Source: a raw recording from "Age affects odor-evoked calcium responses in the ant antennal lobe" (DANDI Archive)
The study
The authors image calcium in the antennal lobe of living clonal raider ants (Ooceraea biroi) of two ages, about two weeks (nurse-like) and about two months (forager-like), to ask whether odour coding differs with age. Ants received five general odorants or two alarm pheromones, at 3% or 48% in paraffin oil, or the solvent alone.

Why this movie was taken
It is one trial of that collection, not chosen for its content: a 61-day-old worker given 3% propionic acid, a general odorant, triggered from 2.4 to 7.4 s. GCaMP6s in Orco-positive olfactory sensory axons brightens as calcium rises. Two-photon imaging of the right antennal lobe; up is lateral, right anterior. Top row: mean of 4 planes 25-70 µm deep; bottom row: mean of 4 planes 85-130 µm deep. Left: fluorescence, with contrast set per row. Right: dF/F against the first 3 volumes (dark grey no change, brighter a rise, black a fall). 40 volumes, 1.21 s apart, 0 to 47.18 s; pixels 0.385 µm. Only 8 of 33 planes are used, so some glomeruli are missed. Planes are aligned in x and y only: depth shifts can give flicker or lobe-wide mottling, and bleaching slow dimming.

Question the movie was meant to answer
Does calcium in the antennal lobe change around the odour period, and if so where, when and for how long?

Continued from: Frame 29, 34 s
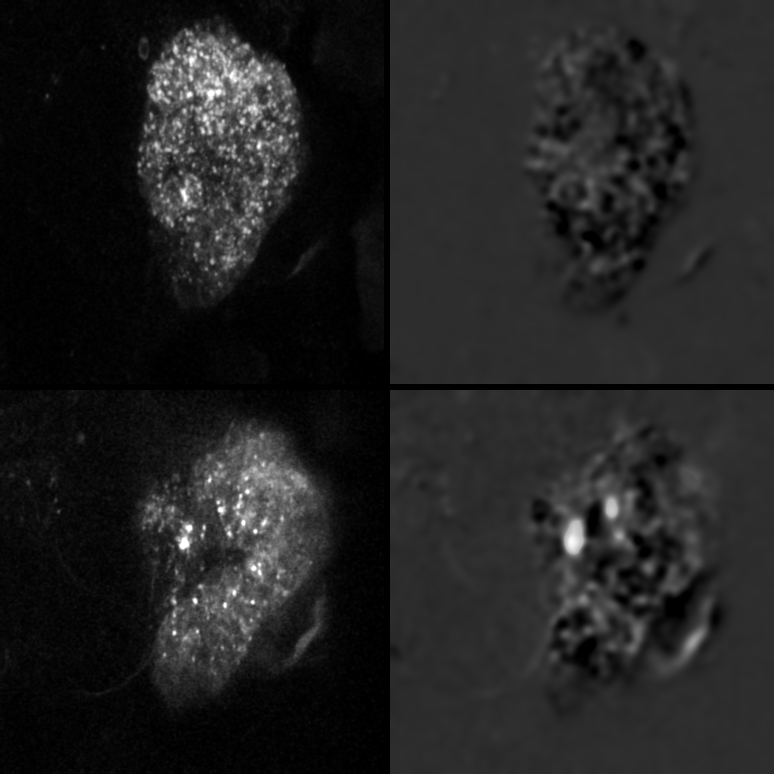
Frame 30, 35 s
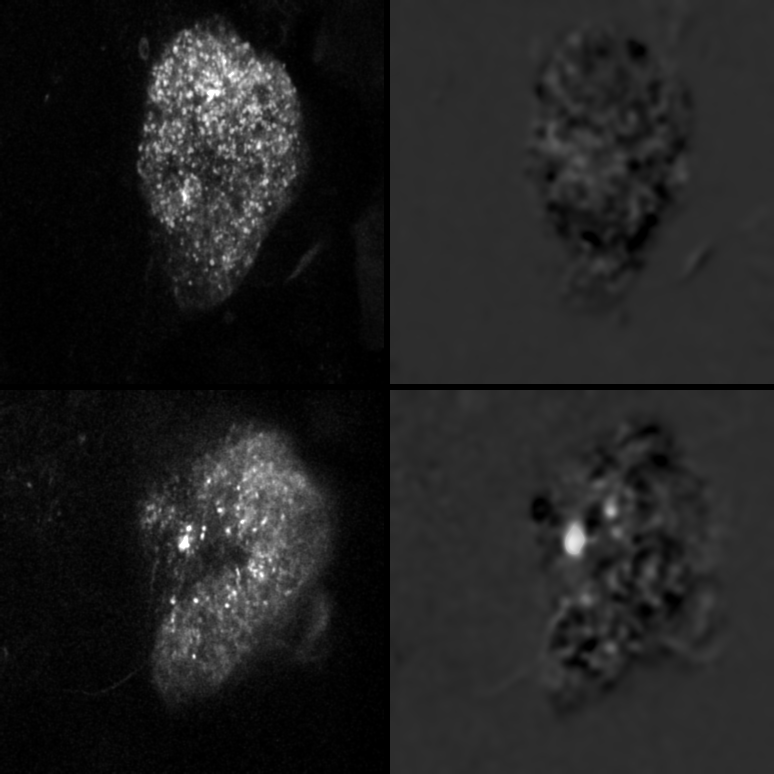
The responding glomerulus still holds its calcium high about 28 seconds after the trigger ended. As the brain eases back, its patch becomes shorter and somewhat smaller, but its axon endings are almost as bright as before in raw fluorescence. Its outline has again changed with the movement, so the smaller patch is probably resampling rather than calcium decline. Prolonged firing and slow clearance remain equally open.

The compact spot lateral and anterior to the responder dims as the dark spot between them weakens, a further paired swing that fits displaced bright axons. The small rise left behind means weakly recruited terminals are not excluded.

The strip beside the deep lobe loses most of its brightening and dark flanks, and the shallow mottling softens as the rounded outline fades. The posterior axon cluster, however, becomes darker and more sharply defined, so the tissue has probably not returned fully to its starting position. Reduced input to that cluster is possible, but its earlier recoveries with movement make it less likely.

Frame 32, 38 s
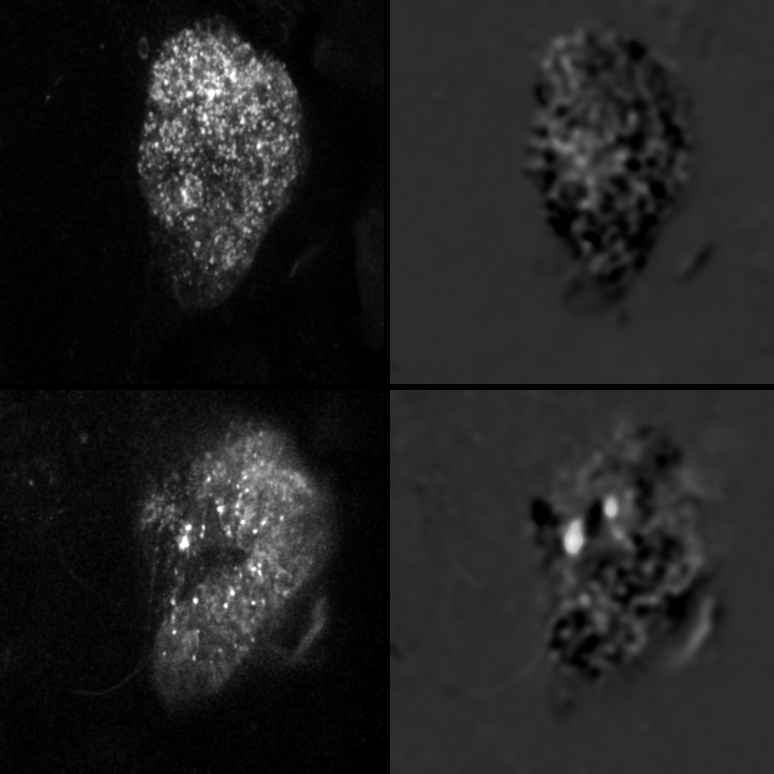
The responding glomerulus still holds its calcium raised about 30 seconds after the trigger ended. Its patch narrows and lengthens by 38 s as the brain moves again, at practically unchanged strength, while its axon endings stay bright in raw fluorescence. The outline has repeatedly changed with movement, so this narrowing is not evidence of calcium decline. Prolonged firing and slow clearance remain unresolved.

The movement now has a clearer depth signature: the strip beside the lobe brightens in the deep planes while it dims in the shallow ones, as expected if the tissue moved along the imaging axis. The shallow mottling coarsens in the same volume, so its new falls toward the medial end need not mean reduced sensory input.

The compact spot lateral and anterior to the responder strengthens as the dark spot between them lengthens, repeating the paired swing that favours displaced axons. The posterior axon cluster darkens further, probably for the same reason.

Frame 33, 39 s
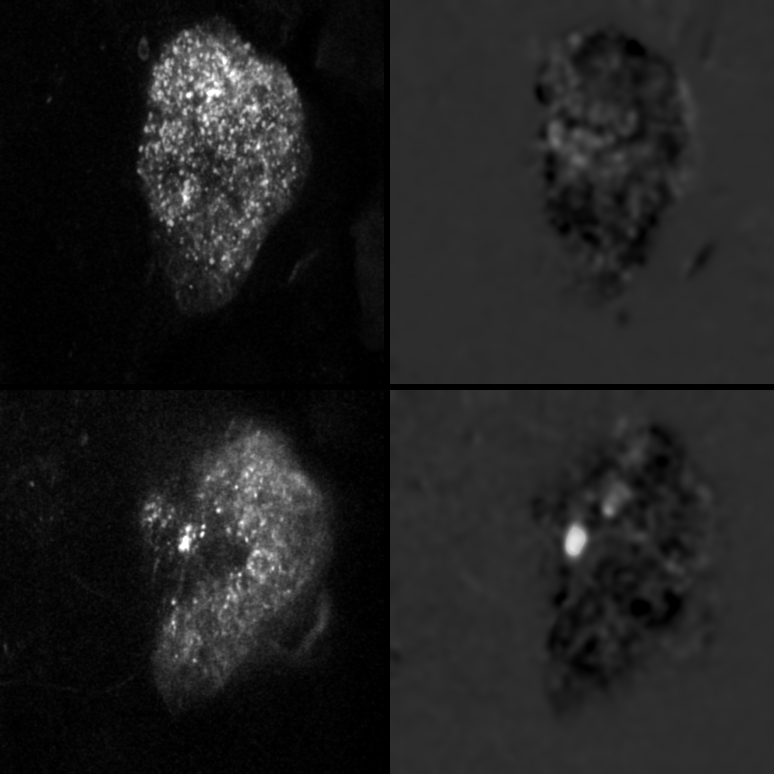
The responding glomerulus still holds its calcium high about 31 seconds after the trigger ended. As the brain swings back within one volume, its patch becomes compact and evenly bright, and its axon endings stay bright in raw fluorescence, so the narrowing at 38 s was probably another resampling effect. Firing that outlasts the puff and slow calcium clearance both remain possible.

The tissue now sits closer to its baseline depth: the posterior axon cluster largely recovers, which argues against reduced input there, while the strip's deep brightening disappears and the mottling softens at both depths. The mild, diffuse falls left across the lobe could be bleaching or incomplete return.

The compact spot lateral and anterior to the responder loses most of its strength as its dark partner weakens, confirming a large displacement component. A weaker, elongated rise remains. Its brightest part in raw fluorescence is still the single bead of an axon that was out of view at the start, so slow drift could leave it in the plane. Weak recruitment of a second glomerulus therefore stays possible but is not strengthened by this calmer position.

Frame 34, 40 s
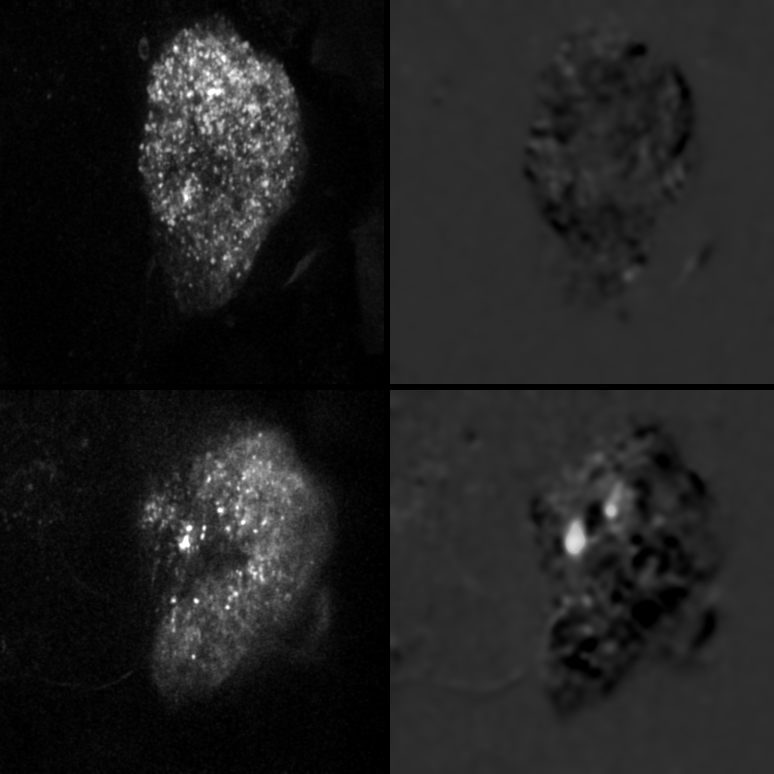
The responding glomerulus still holds its calcium high about 33 seconds after the trigger ended, through another abrupt brain movement. Its patch tapers toward the lateral side, as in earlier reversible swings, while its core and axon endings stay bright, so I see no decline. Prolonged firing and slow clearance remain unresolved.

The deep tissue has probably shifted in depth: the strip beside the lobe turns from little change to a fall, a thin fibre comes into view outside the lobe, and different axon puncta stand out. The strong new falls through the medial half of the deep lobe therefore need not mean reduced sensory input. The shallow mottling softens in the same volume, so the two depths are not affected equally.

Lateral and anterior to the responder, a small round spot sharpens as its dark partner returns, which again fits displaced axons. The fainter, elongated rise seen at 39 s persists as a tail from this spot, so weak recruitment of a second glomerulus stays possible but unproven.

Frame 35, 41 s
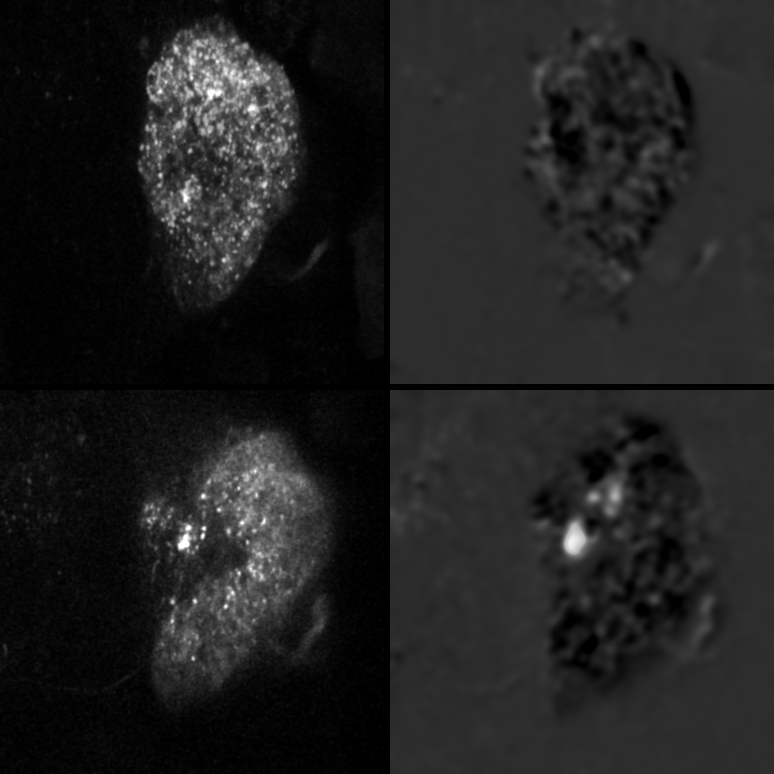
The responding glomerulus still holds its calcium high about 34 seconds after the trigger ended. Its patch even broadens and brightens slightly, to about 190% above baseline, while the tissue around it is resampled, so firing that outlasts the puff and slow calcium clearance both remain possible.

The brain has probably swung back in depth: the strip beside the deep lobe flips from a fall to a rise, the fibre outside the lobe fades, and the strong medial falls seen at 40 s partly break up. In the shallow neuropil, the posterior dark patch returns together with the rounded glomerular outline, the same pairing as at 16 s. This recurrence supports a repeated tissue position rather than renewed loss of sensory input.

Lateral and anterior to the responder, the round spot and tail rearrange into several small patches as their dark partner shrinks and a new dark area appears laterally. Such reshuffling within 1.2 s suits displaced axons, although a rise persists in this region, so weak recruitment remains unproven.

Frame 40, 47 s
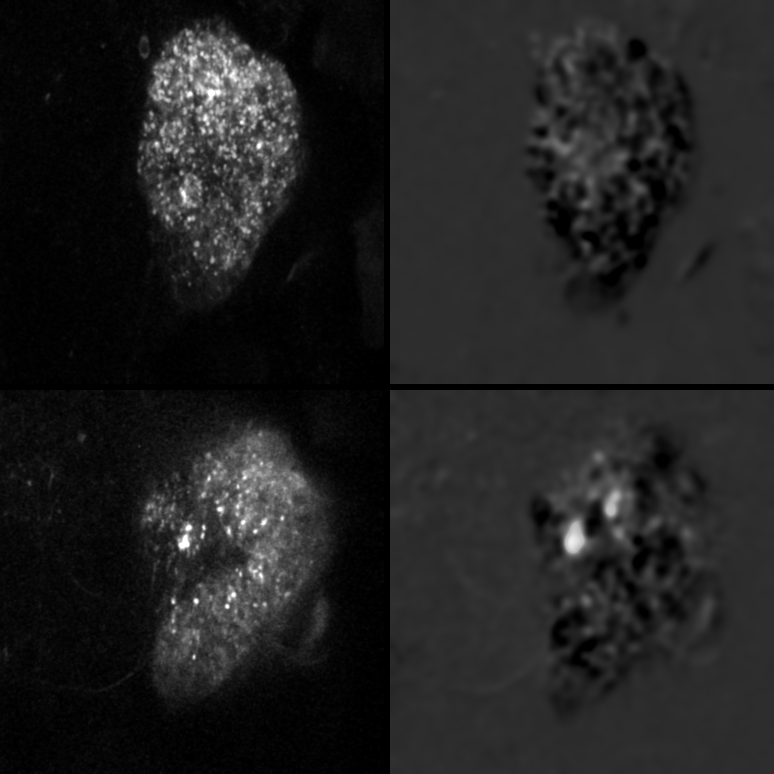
The responding glomerulus ends the recording with its calcium still raised, nearly 40 seconds after the trigger ended. It stands at about 185% above baseline, close to its 14.5 s level, so its calcium shows no steady decline across these last volumes. Its bright axon endings persist throughout, and its patch narrows only slightly at 47 s, as in earlier reversible movements. Slow indicator decay alone does not explain this plateau, but prolonged firing and slow calcium clearance still cannot be separated.

The shallow lobe calms by 46 s, then moves abruptly: mottling coarsens, medial falls spread and the outside strip darkens. The deep lateral ring of puncta reappears, so resampling explains this better than widespread input. The compact lateral-anterior spot strengthens with its dark partner, again favouring displaced axons, although its weaker rise in calmer volumes leaves recruitment possible.

The trial therefore supports one sustained response in the sampled planes; without a solvent comparison here, attributing it to propionic acid remains an inference.

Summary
Orco-positive sensory axons carry antennal odour input into glomeruli, where GCaMP6s reports calcium in the axons rather than the output of their partners. At 0 s no glomerulus stood out. A deep patch on the posterior side of the weakly labelled core, the size of one glomerulus, brightened by about a fifth at 2.4 s and rose steeply by 6.1 s. It kept climbing after the trigger ended, from about 120% above baseline at 8.5 s to a little over 200% at 16 s, and was still near 185% at 47 s, about 40 s after the trigger ended. Odour-driven spikes probably opened calcium channels in terminals sharing one receptor type; continued firing or slow calcium clearance could then maintain the plateau.

The brain moved repeatedly, resampling axons in depth and producing mottling, dimming of a posterior axon cluster and reversible changes in the responder's outline. The responder kept its place through these movements, so displacement is a poor explanation for it. After 16 s its signal wandered between about 150% and 220% with the movements, without a steady decline.

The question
Calcium rises clearly in one deep glomerulus on the posterior side of the core. The rise probably begins in the 2.4 s volume, is evident by 4.8–6.1 s, within the trigger period, and lasts at least 41 s; its end was not recorded. Comparing 0 s with 8, 16, 39 and 47 s shows this best, in both raw fluorescence and dF/F. I saw no convincing response in the shallow planes.

Another 3% propionic acid trial from the same ant supports the odour link: the same glomerulus rose by 6 s, peaked at about 30–40% at 8.5 s from a brighter resting level, then declined slowly. A 3% ethanol trial from this ant showed no rise there. A second spot, lateral and anterior to the responder, is unresolved, but in raw fluorescence its core is a single bead on an axon that movement brings into the plane. Unsampled planes, a baseline that includes 2.4 s and the absence of a solvent-alone trial limit claims about response number, exact size and odour specificity.

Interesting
1. The terminals' calcium keeps rising for about eight seconds after the puff and then stays high. In fly sensory axons, responses to 10 s odours fell rapidly at offset and were back at baseline within 20 s recordings [PMC5960692], so this plateau is unusually long. Neurons may keep firing as odour clings to the antenna, or terminals may clear calcium slowly. In two propionic acid trials listed under other subjects, a shallow glomerulus also rose late, from about 17 s, and stayed bright, so slow sustained signals may not be rare here. I am confident of persistence, but not of its cause. Antennal recordings, odour-concentration measurements and longer imaging with a second, structural label would help separate these.

2. Orco-positive axons respond to an acid trial, although many insects sense acids largely through ionotropic receptors; in mosquitoes, carboxylic acid detection needs the co-receptor Ir8a [PMC12193925]. An odorant receptor may detect propionic acid, or the glomerulus may respond to a contaminant. Airflow is less likely, since the ethanol trial evoked nothing there, although that glomerulus was already bright. Confidence in propionic acid is moderate. Solvent trials, a concentration series and Orco-mutant antennal recordings would test it.

3. The responder's endings were dim at the start of this trial but already bright, relative to the lobe, before odour in the other two trials from this ant. Its resting calcium may vary between trials, perhaps because a plateau like this one carries over, but I do not know the trial order, and a different imaging depth could contribute. Confidence is low. Continuous imaging across successive trials would test this.

